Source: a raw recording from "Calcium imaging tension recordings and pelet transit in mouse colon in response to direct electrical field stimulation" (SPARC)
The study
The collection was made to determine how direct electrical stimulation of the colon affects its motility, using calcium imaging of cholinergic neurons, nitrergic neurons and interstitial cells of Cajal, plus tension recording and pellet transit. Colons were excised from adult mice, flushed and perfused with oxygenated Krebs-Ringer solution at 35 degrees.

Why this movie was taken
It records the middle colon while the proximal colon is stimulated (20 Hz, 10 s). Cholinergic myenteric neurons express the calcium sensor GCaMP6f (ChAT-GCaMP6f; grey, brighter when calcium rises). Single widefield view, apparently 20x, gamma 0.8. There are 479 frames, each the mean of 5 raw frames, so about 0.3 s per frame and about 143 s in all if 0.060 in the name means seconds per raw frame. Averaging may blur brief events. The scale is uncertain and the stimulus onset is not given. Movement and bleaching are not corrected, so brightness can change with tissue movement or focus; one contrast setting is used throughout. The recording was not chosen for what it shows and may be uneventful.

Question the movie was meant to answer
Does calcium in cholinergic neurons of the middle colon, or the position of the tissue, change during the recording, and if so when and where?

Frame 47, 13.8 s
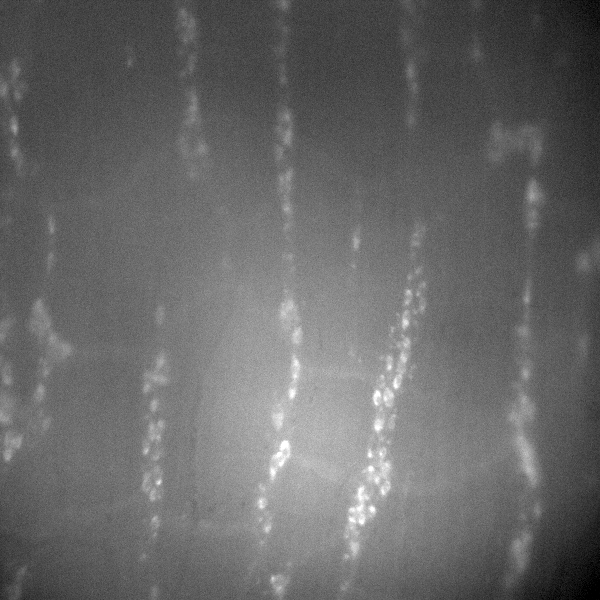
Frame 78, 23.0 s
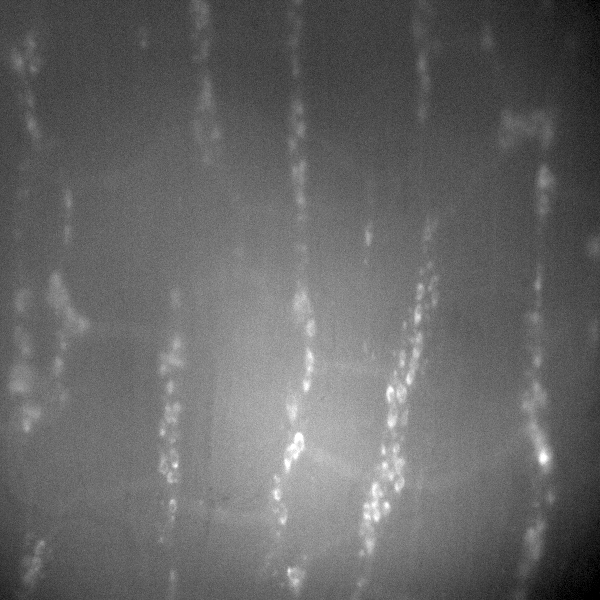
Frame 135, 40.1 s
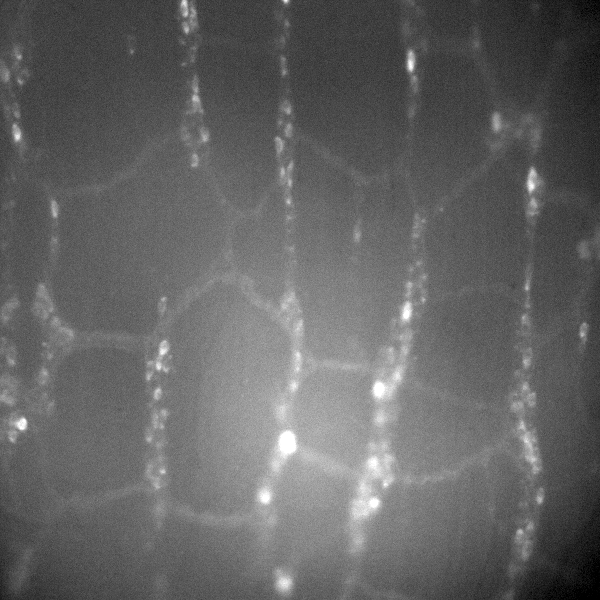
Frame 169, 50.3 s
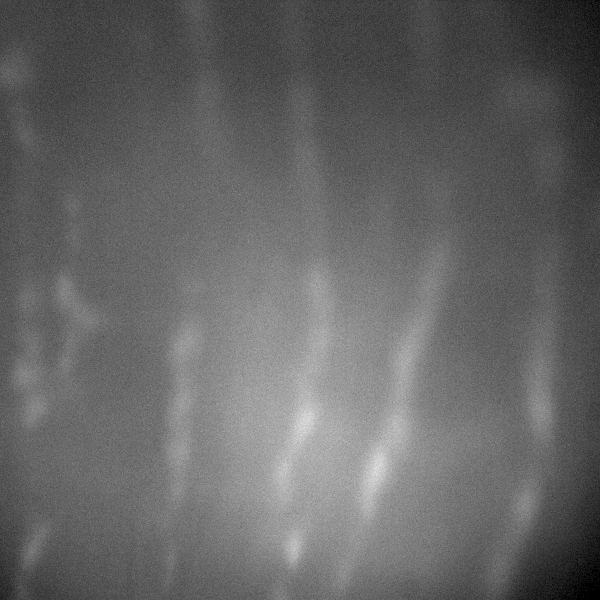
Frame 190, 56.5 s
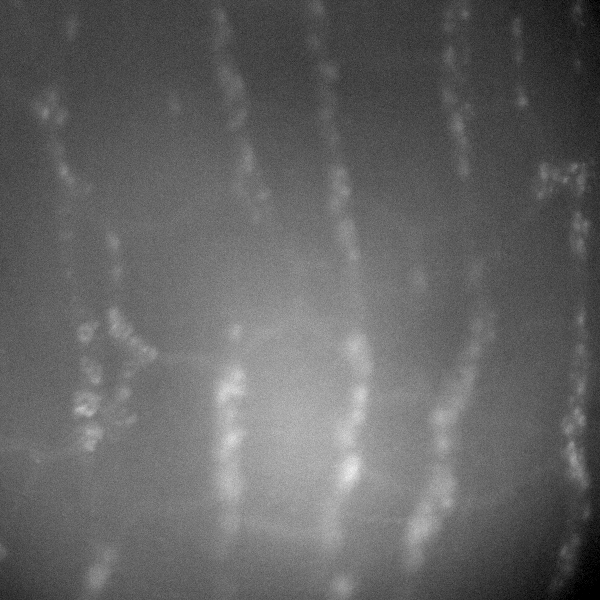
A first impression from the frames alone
Selective recruitment across the network lights somata and axon strands together, with a focus-matched comparison later in the same movie. Seen: from about 37 s scattered somata in every chain turn from rims into filled bright cells, and a polygonal network of strands that is faint or absent at 36.5 s stands out at 40.1-40.7 s. Many neighbouring somata do not join. Focus changes too: peripheral chains sharpen while the center blurs. However, at 89.7 s the periphery is again sharp and the center blurred, yet the strands look faint and no filled cells appear. So 89.7 s is a rough natural control for focus, and calcium in axons is the better explanation at 40 s. Inference: descending pathways from the proximal stimulus recruit a subset. The movie has no stimulus marker, so evoked origin rests on the similar timing in sister recordings.

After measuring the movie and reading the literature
Gut nerve strands light up during distant stimulation
In a recording where the upper mouse colon was stimulated electrically, all 18 measured nerve strands and about a quarter to a third of 129 measured nerve-cell spots in the middle colon brightened with calcium for roughly the length of the stimulus, shortly before the tissue contracted.

First, what could not be tested: there is no stimulus log, sham stimulus or drug for these recordings, so the cause and pathway are inferred. The observation itself holds.

I aligned the movie and measured 18 internodal strands. During frames 130-138 all 18 stood higher above background than in any of 131 control frames, and 17 of 18 also exceeded every control frame in total cross-strand signal, which modest blurring should largely preserve. At frame 301, the reader's comparison, strands were at baseline. Peripheral focus did improve, and strands were picked on the event image, but neither easily explains a doubled total signal. Averaging, gamma and clipping alter timing and amplitude; they cannot create the rise.

Recruitment was selective: 30 of 129 soma-like spots passed a strict test and 41 a looser one, while sham windows gave none or one. Some spots fired later and were not counted.

Strands reached half-maximum at a median of frame 127.2 against 129.6 for responding spots, although the earliest spot preceded every strand. Strand signal sank to about a third, then fell abruptly at frames 162-164. Large movement followed within a few frames.

The strand rise repeated in four of four other neuronal movies, beginning at frames 123-127; an abrupt end about 40 frames later was seen in three, and the fourth showed none before movement. A Kit movie, whose neurons are unlabelled, showed no step, which argues against a lamp artefact.

The record's time scale is probably wrong. The laboratory's Methods describe two-minute videos at 20 frames per second with 10 s of stimulation from 30 s. At 0.25 s per averaged frame the rise comes just after 30 s and lasts about 10 s.

The best explanation is that the stimulus excites axons in the strands and a subset of cholinergic somata. Direct drive of those axons is likelier than relay, but not secure: strands rise 0.5-1.5 s after the nominal start, far longer than conduction needs, and the start may have been hand-timed. Synaptic recruitment of somata rests on other work: hexamethonium blocked the mucosally evoked response, and stimulated connectives excite these neurons through nicotinic or serotonin receptors.

The main result is published. PMC11937701 reports rapid responses in some but not all cholinergic neurons after proximal stimulation, with movement usually just after it ends. I did not find the strand signal in the passages read. It faded in four of four cholinergic movies and stayed high in the one nitrergic movie, a difference to test with more animals, single axons and nicotinic block.

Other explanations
1. Focus shift alone: about 3%. For: peripheral sharpness peaks at frames 130-137. Against: the cross-strand integral more than doubles, 131 control frames do not reach it in 17 of 18 strands, unchanged spots lie beside filled ones, and the rise repeats in 4 of 4 movies.
2. Spontaneous motor complex coinciding by chance: about 1%. Against: onset at frames 123-127 in five recordings.
3. Lamp or electrical pickup: below 1%. Against: most spots hardly change, and there is no step in the Kit movie.
4. Stretch or movement activating middle-colon neurons: about 10% as a contributor. For: a 16 px movement at frames 118-122, a slow shift during the response, and a frame-difference peak at onset in 21_0125, which may be movement or the brightening itself. Against as main cause: earlier phasic movements in the main movie gave no strand rise.
5. Strand signal from axons of synaptically recruited neurons, local or relayed: about 35%. For: the lag above, the earliest spot, overlapping time courses. Against: median strand lead and abrupt end.
6. Antidromic invasion of somata with oral projections: possible for the earliest spots, not separable at this frame rate.

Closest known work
Nearest, opened: PMC11937701. Same stimulus, region, reporter and partial cholinergic recruitment before the contraction; hexamethonium blocked the mucosally evoked response. Left as new: only the time course of the strand signal, not found in the passages read.
PMC8365335 (opened in passages): stimulating axonal connectives excites ChAT-GCaMP6f neurons through nicotinic and 5-HT3 receptors, with electrodes 5-6 mm away. Differs: explants, responses measured in neurons.
PMC4639702 (opened in passages): GCaMP3 in intact mouse colon; says fibre and varicosity activity was not resolved at low power but could be at higher power (citing Bayguinov 2012). No proximal EFS in the passages read.
PMC4856478 (Bayguinov 2012, varicosities during the motor complex): tried, not in the open collection; may contain overlapping fibre data.

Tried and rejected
Whole-frame mean brightness: dominated by movement and drift. Registration failed in frames 169-213, was patchy to about 285, and failed in frames 2-28 and parts of 321-327 and 355-363; these were excluded, so nothing is claimed about calcium during the contraction. Whole-image high-pass brightness as a stimulus marker gave onsets at frames 123-130 and offsets confused by movement, so strand traces replaced it. A travelling wave across strands: half-rise against y r = -0.24, against x r = 0.17, no clear gradient. The stated 0.3 s per frame was rejected as unlikely. The reader's single-frame focus control was replaced by 131 control frames.

